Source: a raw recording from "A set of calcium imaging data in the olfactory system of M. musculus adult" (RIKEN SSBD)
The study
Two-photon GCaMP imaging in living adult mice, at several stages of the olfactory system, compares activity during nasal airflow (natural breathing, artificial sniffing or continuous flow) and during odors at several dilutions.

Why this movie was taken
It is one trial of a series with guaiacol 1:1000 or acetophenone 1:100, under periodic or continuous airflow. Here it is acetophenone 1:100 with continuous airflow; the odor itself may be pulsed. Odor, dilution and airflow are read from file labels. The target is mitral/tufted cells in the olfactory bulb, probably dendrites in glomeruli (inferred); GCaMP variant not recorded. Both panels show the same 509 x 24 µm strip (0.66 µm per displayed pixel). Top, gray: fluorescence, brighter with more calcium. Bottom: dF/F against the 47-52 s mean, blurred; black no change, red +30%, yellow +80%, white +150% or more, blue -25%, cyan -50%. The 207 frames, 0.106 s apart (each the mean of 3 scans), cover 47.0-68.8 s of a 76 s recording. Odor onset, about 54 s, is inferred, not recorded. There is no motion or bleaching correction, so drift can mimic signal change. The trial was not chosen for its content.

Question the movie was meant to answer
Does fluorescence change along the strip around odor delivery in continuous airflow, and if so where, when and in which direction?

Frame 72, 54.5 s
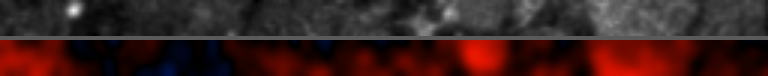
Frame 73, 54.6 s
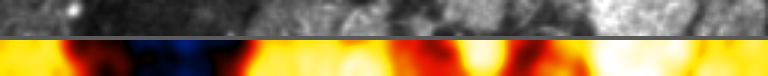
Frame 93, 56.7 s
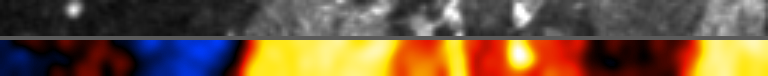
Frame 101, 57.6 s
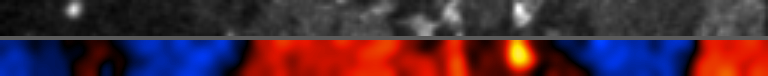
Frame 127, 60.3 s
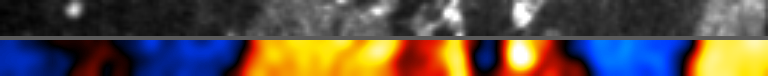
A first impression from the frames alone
The groups that rise first are the ones that later adapt into suppression; the late starters become the rhythmic bursters. Seen: at 54.5 s the end group, the mid-strip patch and the far neuropil are already clearly raised (about 18-30%), while the tufts before the cluster and at the far end have barely begun. One frame later all are strongly active. The three early groups then lose their response, two by about 56.7 s and the patch by about 58.2 s, and all go below baseline. The two late groups give ten bursts. The five groups therefore sort the same way by onset order and by fate, a link the notes do not draw. Established: strongly driven receptor neurons can respond earlier and adapt or enter depolarization block. Inference: the early groups may have receptors that are saturated at this dilution and cannot follow pulses. Alternatively, the early groups may answer an airflow or valve transient and the late ones the odor itself; their jump at guaiacol onset would fit that.

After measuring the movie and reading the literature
Faster-rising groups fall silent for one odor only
In one strip of a mouse's smell centre, the three of five responding areas that brightened slightly sooner to acetophenone were the three that stopped following its pulses in 3 of 3 trials, but with guaiacol the pattern failed in 3 of 3 trials, and the small head start may reflect a steeper rise and not an earlier start.

As acetophenone arrives, three of five responding dendrite groups brighten slightly ahead of the other two, and the same three stop following the odor pulses. That match is real in the pixels. At frame 72 the early groups stand at 11-20% of their own first peak, the late ones at 3-4%. All three acetophenone trials of this field sort the same way at thresholds from 20 to 65% of peak, with average leads of 15, 30 and 17 ms. At 80% the sorting fails in six of nine tests, and at a fixed raw brightness it fails in all three trials.

Whether those groups start earlier is not shown. Each displayed frame averages three scans, and a simulation with identical onsets but a steeper rise, or a saturating indicator under stronger drive, gives spurious leads of 11-24 ms. The lag could therefore come from averaging and kinetics. Averaging cannot produce the difference in fate: the early groups' peaks fall from 266-387% to below baseline over ten cycles, while the late groups still reach 228-280%. In periodic air one late group also runs down to about a third. In the main movie all five groups end below baseline after the odor.

The link does not generalise. In all three guaiacol trials it fails: the patch is first or tied and keeps following pulses, the end group follows too, the group before the cluster is latest and fails after one pulse, and only the far end is both early and declining. Across groups the lag-fate correlation is +0.6 to +0.9 in acetophenone and -0.7 to -0.9 in guaiacol; pooled over ten odor-group pairs it is 0.13. Within acetophenone a sixth, dim region rises late yet collapses in three of three trials, and the patch, first to rise, is slowest to fade.

The best account is that acetophenone 1:100 drives three groups hard, so they rise steeply and then adapt. Drive and adaptation are inferred, and first-peak amplitude does not sort the fates, though the indicator may be saturating. Return of bursting in the late groups after the odor in periodic air fits falling residual odor, which was not measured. A valve transient is unlikely because the same groups behave differently for two odors, but no blank trial exists. With five groups in one field, coincidence remains possible.

Strong adaptation at high concentration beside steady glomeruli is published (PMC8059884). What is left is a coincidence of rise order and collapse in five groups for one odor. The probable source paper and Lecoq 2009 could not be read. Full-rate scans, blanks and a dilution series would decide.

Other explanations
1. The 'lead' is rise steepness, indicator nonlinearity and 106 ms averaging, with equal onsets. For: simulation yields 15-24 ms from these alone, sorting mostly fails at 80% of peak, bins with bigger raw peaks cross sooner (rho -0.63 to -0.68). Against: the split also holds at 20% of peak, but the simulation produces leads there too (9-20 ms); so nothing here excludes it. About 0.4 for the whole lag. It would not explain the fates, and it is compatible with the best explanation.
2. Chance match of group-specific rise time and fate. For: 1 in 10 of the 3-versus-2 partitions match, replicate trials reuse the same five groups, the sixth region is an exception and guaiacol reverses the relation; C is first or tied in 6 of 6 trials regardless of fate. About 0.3.
3. Airflow or valve transient drives the early groups. For: no blank trial. Against: A, C, D fall silent in later acetophenone pulses yet follow ten guaiacol pulses, and B fails guaiacol after pulse 1, so responses depend on odor; pre-odor sniff modulation (11-23%) does not separate early from late groups. About 0.05 as sole cause.
4. Bulbar lateral inhibition silences the groups. Cannot be separated from peripheral adaptation here. The form in PMC12236928 predicts suppression of later, not earlier, groups. About 0.15 as main cause of the collapse. (Probabilities refer to different parts of the finding and need not sum to 1.)

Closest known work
Nearest opened: PMC8059884 (passages read). Glutamate input to M/T dendrites: glomerulus- and odor-specific latencies, and many glomerulus-odor pairs change from steady inhalation-locked transients at low concentration to strongly adapting ones at higher. Same: adapting and locked glomeruli coexist, odor-specific, suppression possibly from OSN adaptation. Left as new: only that rise order and collapse coincided for five groups with one odor, not a general rule.
PMC6666444 (Lecoq 2009, 'Peripheral adaptation codes for high odor concentration in glomeruli'): could not be opened; likely closest mechanism, judged by title and citation.
PMC12236928 (passages read): early glomeruli presumed high affinity, M/T output of late ones suppressed; opposite direction of fate, within a sniff.
PMC6397951 (passages read): glomerulus-specific onset latencies across about 150 ms in juxtaglomerular cells; no fate link in passages read.
PMC4672005 (passages read): concentration and adaptation act similarly on M/T responses.
PMC9145232 (search extract only): M/T coupling to odor fluctuations up to at least 20 Hz.
PMC4585128 (search extract only): habituation after 30 s of odor.

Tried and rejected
Frame-72 dF/F alone was replaced by fraction of own peak and half-rise. Bin-wise correlations (rho +0.49, +0.58, +0.55 acetophenone; -0.72, -0.58, -0.63 guaiacol) are not used for significance because neighbouring bins share a group; group-level values replace them. A check bin times for trial 103 were distorted by one early false crossing. An earlier draft of this report treated normalisation to peak as removing the amplitude confound; the simulation in a check shows it does not, so the claim of earlier onset was withdrawn. First-peak amplitude as a measure of drive was tested and does not sort fate.

